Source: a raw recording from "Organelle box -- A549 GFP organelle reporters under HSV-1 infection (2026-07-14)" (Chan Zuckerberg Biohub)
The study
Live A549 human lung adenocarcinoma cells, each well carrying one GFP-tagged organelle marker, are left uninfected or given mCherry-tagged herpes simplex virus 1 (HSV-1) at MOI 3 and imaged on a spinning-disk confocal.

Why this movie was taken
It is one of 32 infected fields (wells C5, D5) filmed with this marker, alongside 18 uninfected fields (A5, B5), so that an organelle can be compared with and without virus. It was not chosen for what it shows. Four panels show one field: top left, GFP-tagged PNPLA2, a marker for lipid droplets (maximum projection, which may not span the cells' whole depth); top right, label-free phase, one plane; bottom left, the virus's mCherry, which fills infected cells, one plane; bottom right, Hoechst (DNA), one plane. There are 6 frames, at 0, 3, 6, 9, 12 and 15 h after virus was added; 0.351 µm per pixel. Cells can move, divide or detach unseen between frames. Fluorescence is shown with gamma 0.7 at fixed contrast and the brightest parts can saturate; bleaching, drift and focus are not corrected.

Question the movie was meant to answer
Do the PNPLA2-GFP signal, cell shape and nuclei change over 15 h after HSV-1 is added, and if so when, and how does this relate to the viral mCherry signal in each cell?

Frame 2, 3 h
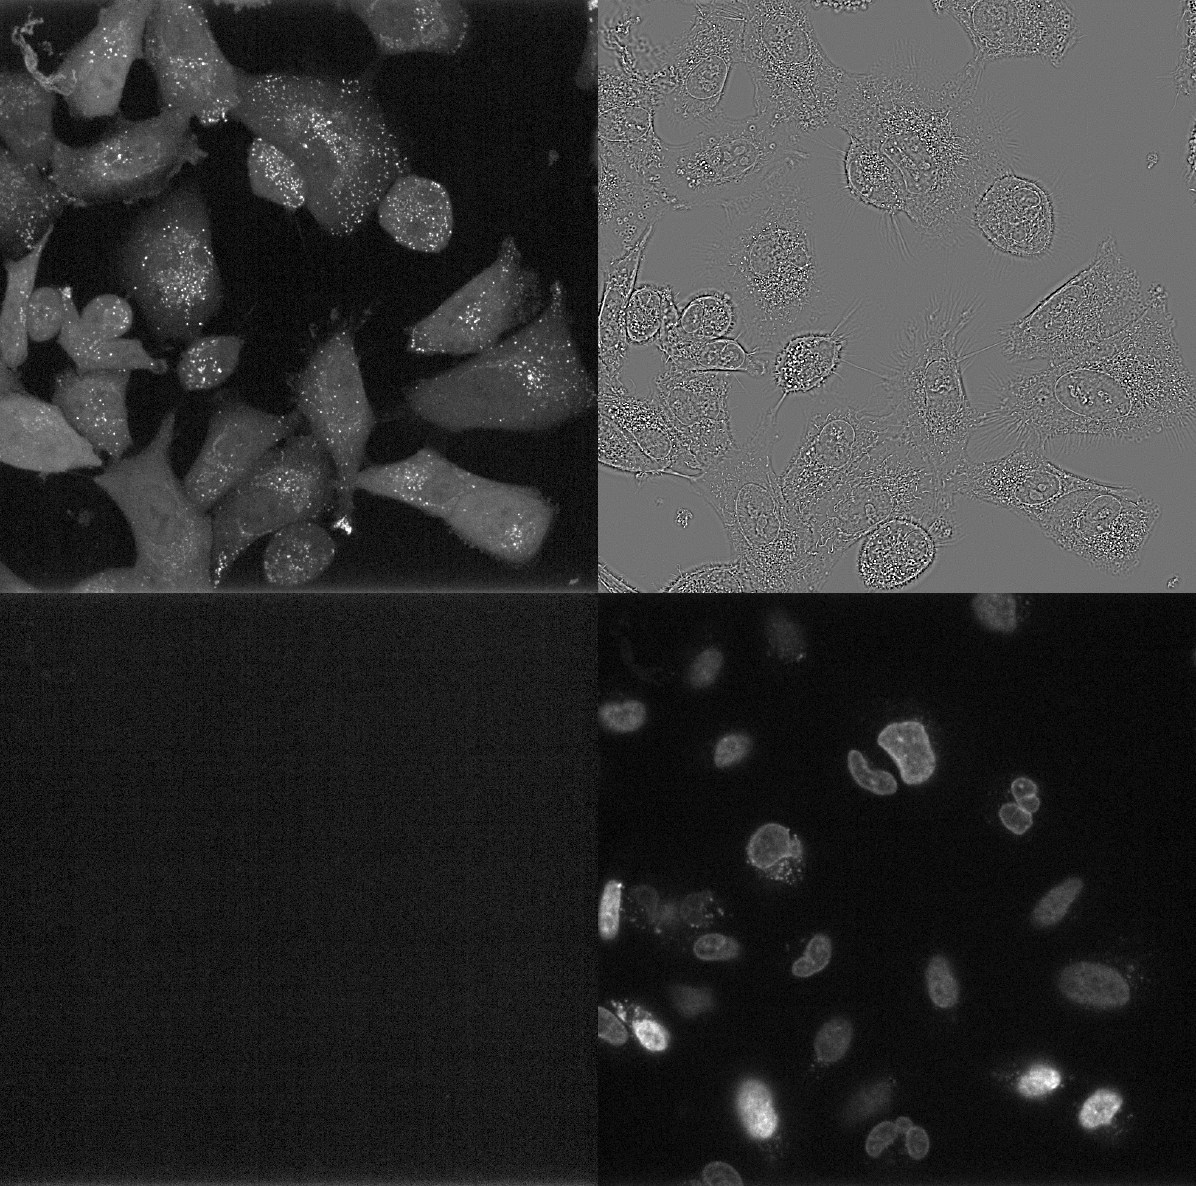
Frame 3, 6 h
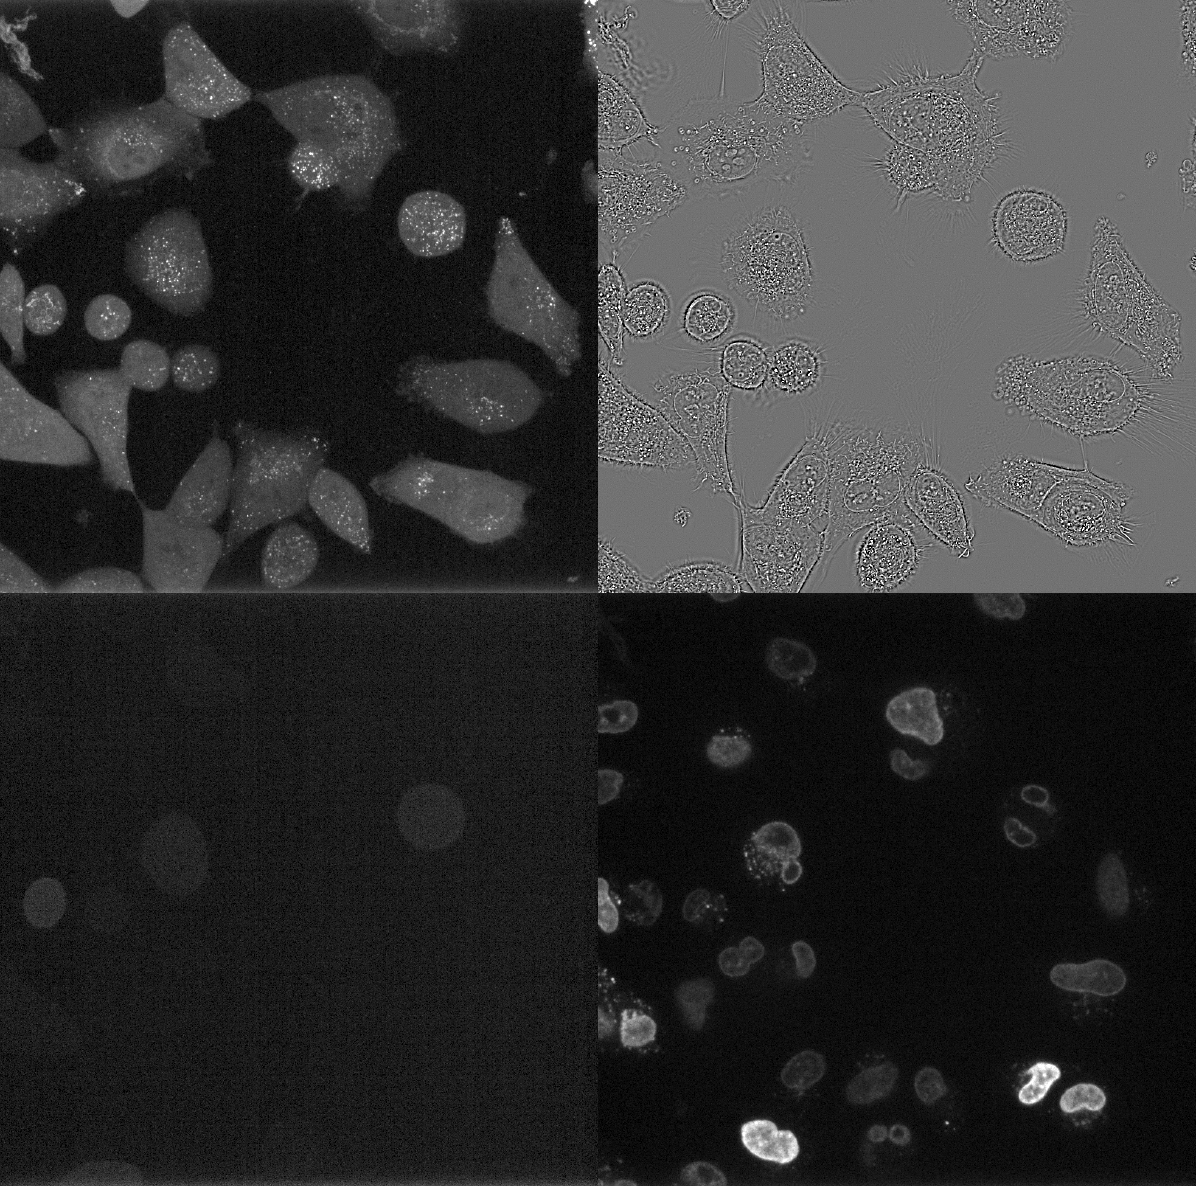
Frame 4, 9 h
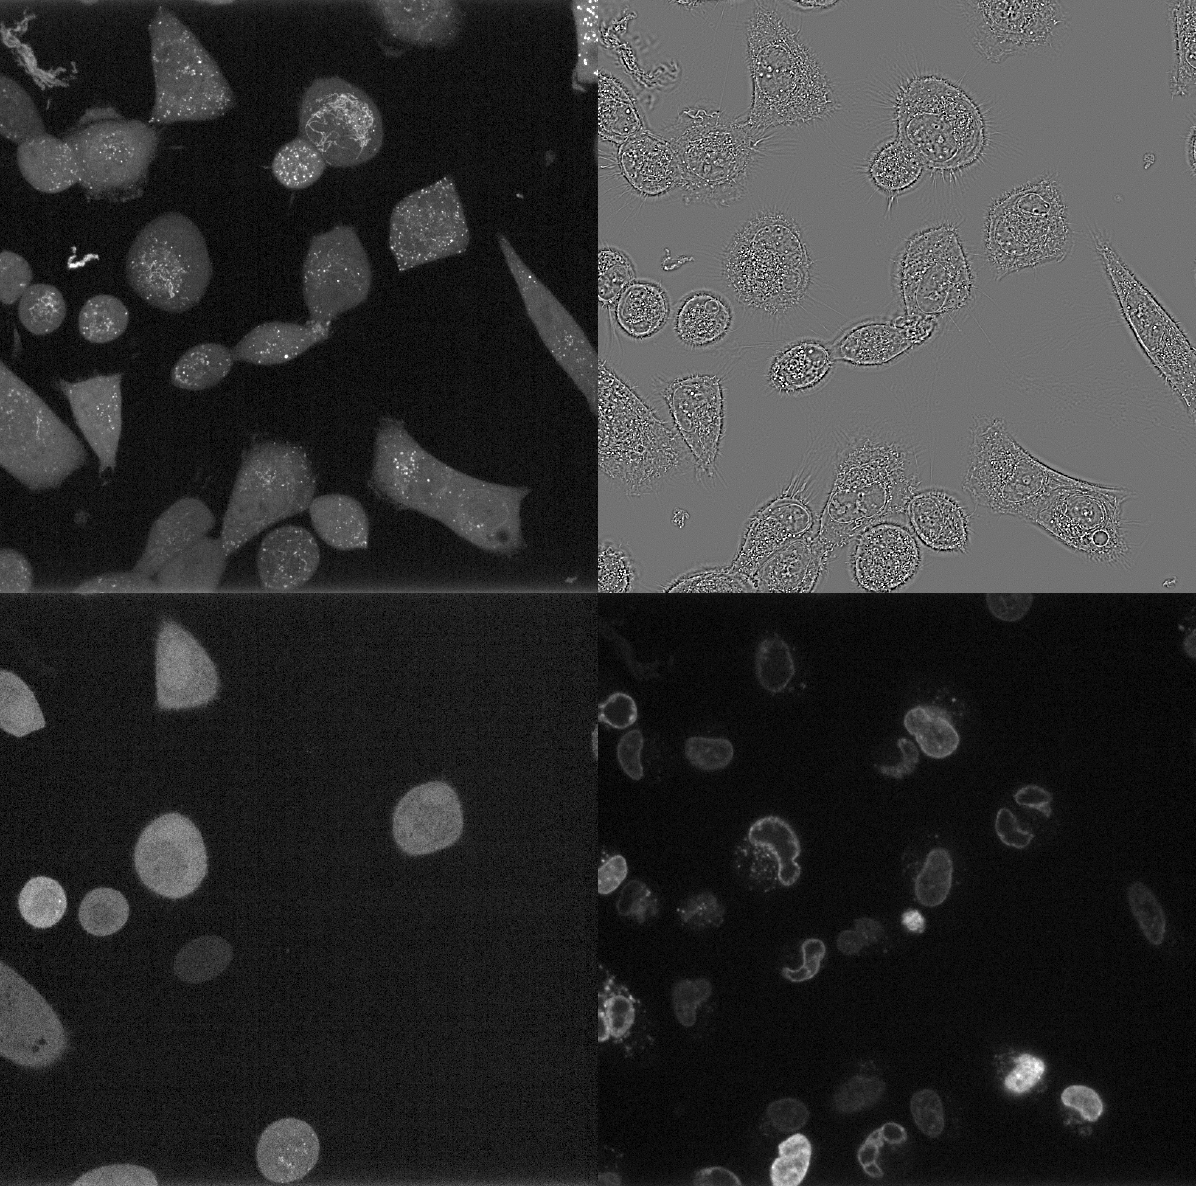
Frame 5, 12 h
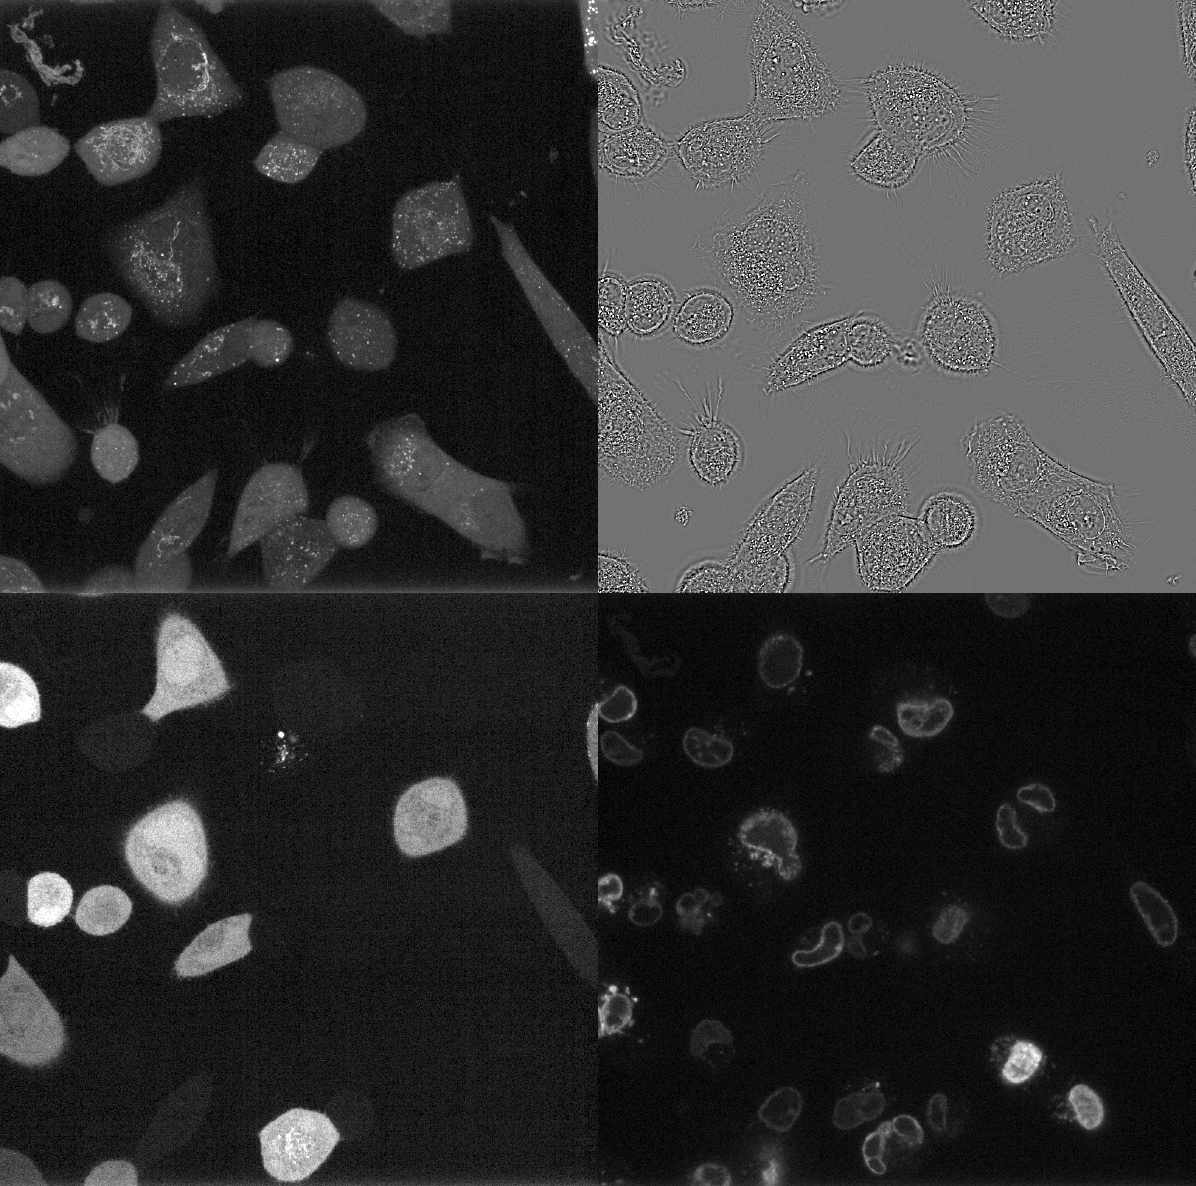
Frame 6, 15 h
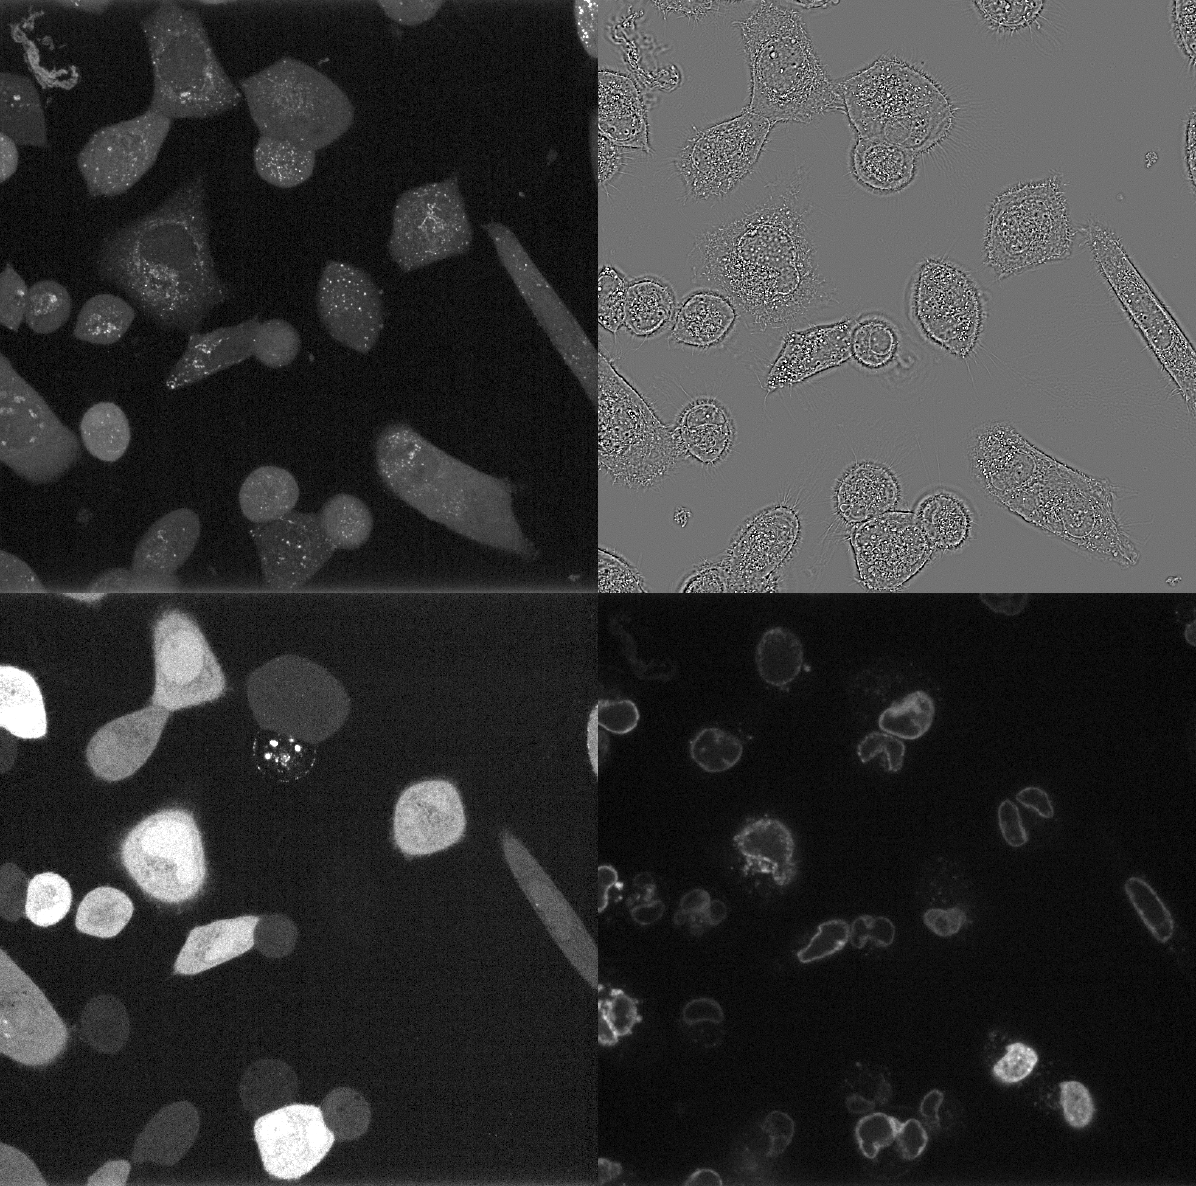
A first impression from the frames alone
PNPLA2-GFP transiently forms long threads, in different infected cells at different times. Seen: PNPLA2 changes from puncta to long curved or branched threads in the large cell at 9 h, which are gone at 12 h. Other cells show them at 12 h and another at 15 h. Notes: three uninfected fields had no long threads, a second infected well did, and a third infected field had no obvious ones. The large cell shows them before detectable mCherry, while other cells show them after strong mCherry. Known: PNPLA2 can sit on ER and lipid droplets. Inference: the threads could be enzyme on remodelled ER, droplets aligned on bundled filaments, or droplets fused along membrane. The lack of a fixed delay from reporter onset suggests a trigger other than reporter level, such as shape change.

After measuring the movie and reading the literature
Fat-breaking enzyme briefly forms threads in infected wells
In lung cells given herpes simplex virus, a lipid-droplet enzyme that usually appears as dots formed long threads around the nucleus in 11 cells across all three infected fields opened and in no cell seen in three uninfected fields; what the threads are made of is untested.

What the threads are made of cannot be tested here: there is no tubulin, mitochondrial, ER or lipid label, and no untagged control. An automated infected-versus-uninfected test was run and failed to separate the groups. The claim below therefore rests on shape judged by eye.

PNPLA2 (ATGL) is the lipase that starts breakdown of stored fat. In these A549 cells its GFP tag marks dots, probably lipid droplets, over a diffuse background. The first reader's threads are present. The large upper cell has dots to 6 h, a curved web around and over its nucleus at 9 h, and almost none at 12 h. A dense web in the lower-left cell at 12 h was missed. In all I found 11 thread cells: five in this field, five in D5_11 and one in D5_5. Three uninfected fields, 21 frames, showed dots and a faint nuclear rim or reticulum but no such webs. In shuffled label-free crops I called threads in 6 of 24 infected and 0 of 24 uninfected, but 0 of 8 in D5_5. By well it is two against two.

Of seven cells that could be followed, six lost or much reduced their threads by the next frame. Relative to mCherry, three of 11 had it near background and three had it newly risen; two had it strong well before, central-left spans onset and later, and two have no established earlier level. So the first reader is right that the delay is not fixed, but threads often fall near reporter onset. mCherry is one plane while GFP is a projection, and D5_5 cell identity is uncertain, so near-background readings could partly reflect focus. Rounding is an unlikely trigger: many round cells lack threads and some flat ones have them.

Could the projection make them? It can line up separate dots, and my intensity profiles did not distinguish threads from puncta except by length (9-20 µm against 4 µm). Branching loops over the nucleus, absent from uninfected fields with denser dots under the same projection, argue against it.

I favour PNPLA2-bearing membrane or droplets on a briefly bundled microtubule cage (about 40%, inferred). The nearest paper read, PMC2882321, shows GFP-ICP0 in transient nucleus-encircling lines in HSV-1-infected Vero cells. Elongated mitochondria and ER/ERGIC tubules are strong rivals. No paper comes with the record, and searches found no PNPLA2 threads in infection. Ten-minute imaging with the missing markers, scored blind with all cells counted, would decide it.

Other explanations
1. Enzyme on elongated, branched mitochondria (about 25%). For: HSV-1 makes mitochondria longer, branched and perinuclear (PMC9262197, PMC11045090); the lower-left and D5_5 webs look like a fused mitochondrial network. Against: that change lasts into late infection, while threads were gone or reduced in the next frame in 6 of 7 followed cells. Untested.

2. Enzyme held on ER, ER-exit or ERGIC tubules (about 25%). For: ATGL accumulates on ER/ER-exit structures when delivery to droplets is blocked (PMC3138737); uninfected cells show faint nuclear-rim signal. Against: long threads are not described in the passages read. Compatible with the microtubule account. Untested.

3. Autofluorescence, for example of mitochondria (about 5%). For: dim uninfected cells show a faint mitochondria-like texture. Against: threads are bright and accompanied by loss of puncta. No untagged control.

4. Projection, folded edges, overlap or debris (about 4%). A maximum projection can superpose separate puncta into lines, and the profile test did not exclude closely spaced droplets. Against: smooth branching loops over the nucleus, not seen in uninfected fields made with the same projection and with denser puncta. Debris outside cells was not counted.

5. Red-to-green bleed-through (about 1%). Against: three thread cells have near-background mCherry.

6. Cell rounding as the trigger. Many rounded infected cells lack threads, and flat triangular and spindle cells have them, so rounding is neither sufficient nor necessary. By eye, not scored.

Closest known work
NEAREST, passages read: PMC2882321. Same: transient lines encircling the nucleus in early HSV-1 infection, tied to microtubule reorganisation. Differs: the viral protein ICP0 in Vero cells. Left as new: a host lipid-droplet lipase doing something similar in shape, in A549 cells; whether it is the same scaffold is unknown.
- PMC9262197 (passages read): HSV-1 transiently enlarges lipid droplets, elongates and branches mitochondria, compacts microtubules. Differs: no PNPLA2 or transient threads in passages read.
- PMC11045090 (passages read): thin, elongated perinuclear mitochondria. Differs: other organelle, lasting change.
- PMC8280141 (passages read): droplet number rises after HSV-1 in astrocytes. Differs: number, not shape.
- PMC3138737 (passages read): ATGL on ER/ER-exit structures when delivery is blocked. Differs: no virus, no long threads described.
- PMC7316345 (abstract only): ATGL in hepatitis C virus assembly. Differs: other virus.
- PMC4446796 (abstract only): droplets on detyrosinated microtubules in starvation. Differs: dispersal, no virus.

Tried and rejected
- Ridge filter: traced noise and edges, unusable.
- Segmented line score and path lengths: no infected/uninfected separation; missed two dense webs.
- Along-thread evenness: did not discriminate threads from puncta; only length did.
- Bleed-through, bleaching, debris and rounding: judged unlikely.
- 'Absent from a third infected field': wrong for D5_5 at 12 h.
- 'No fixed delay from reporter onset': upheld, though 6 of 11 cluster near onset.
- Searches for PNPLA2 threads, ATGL on mitochondria and droplets on filaments in infection: no match; a last search was refused.

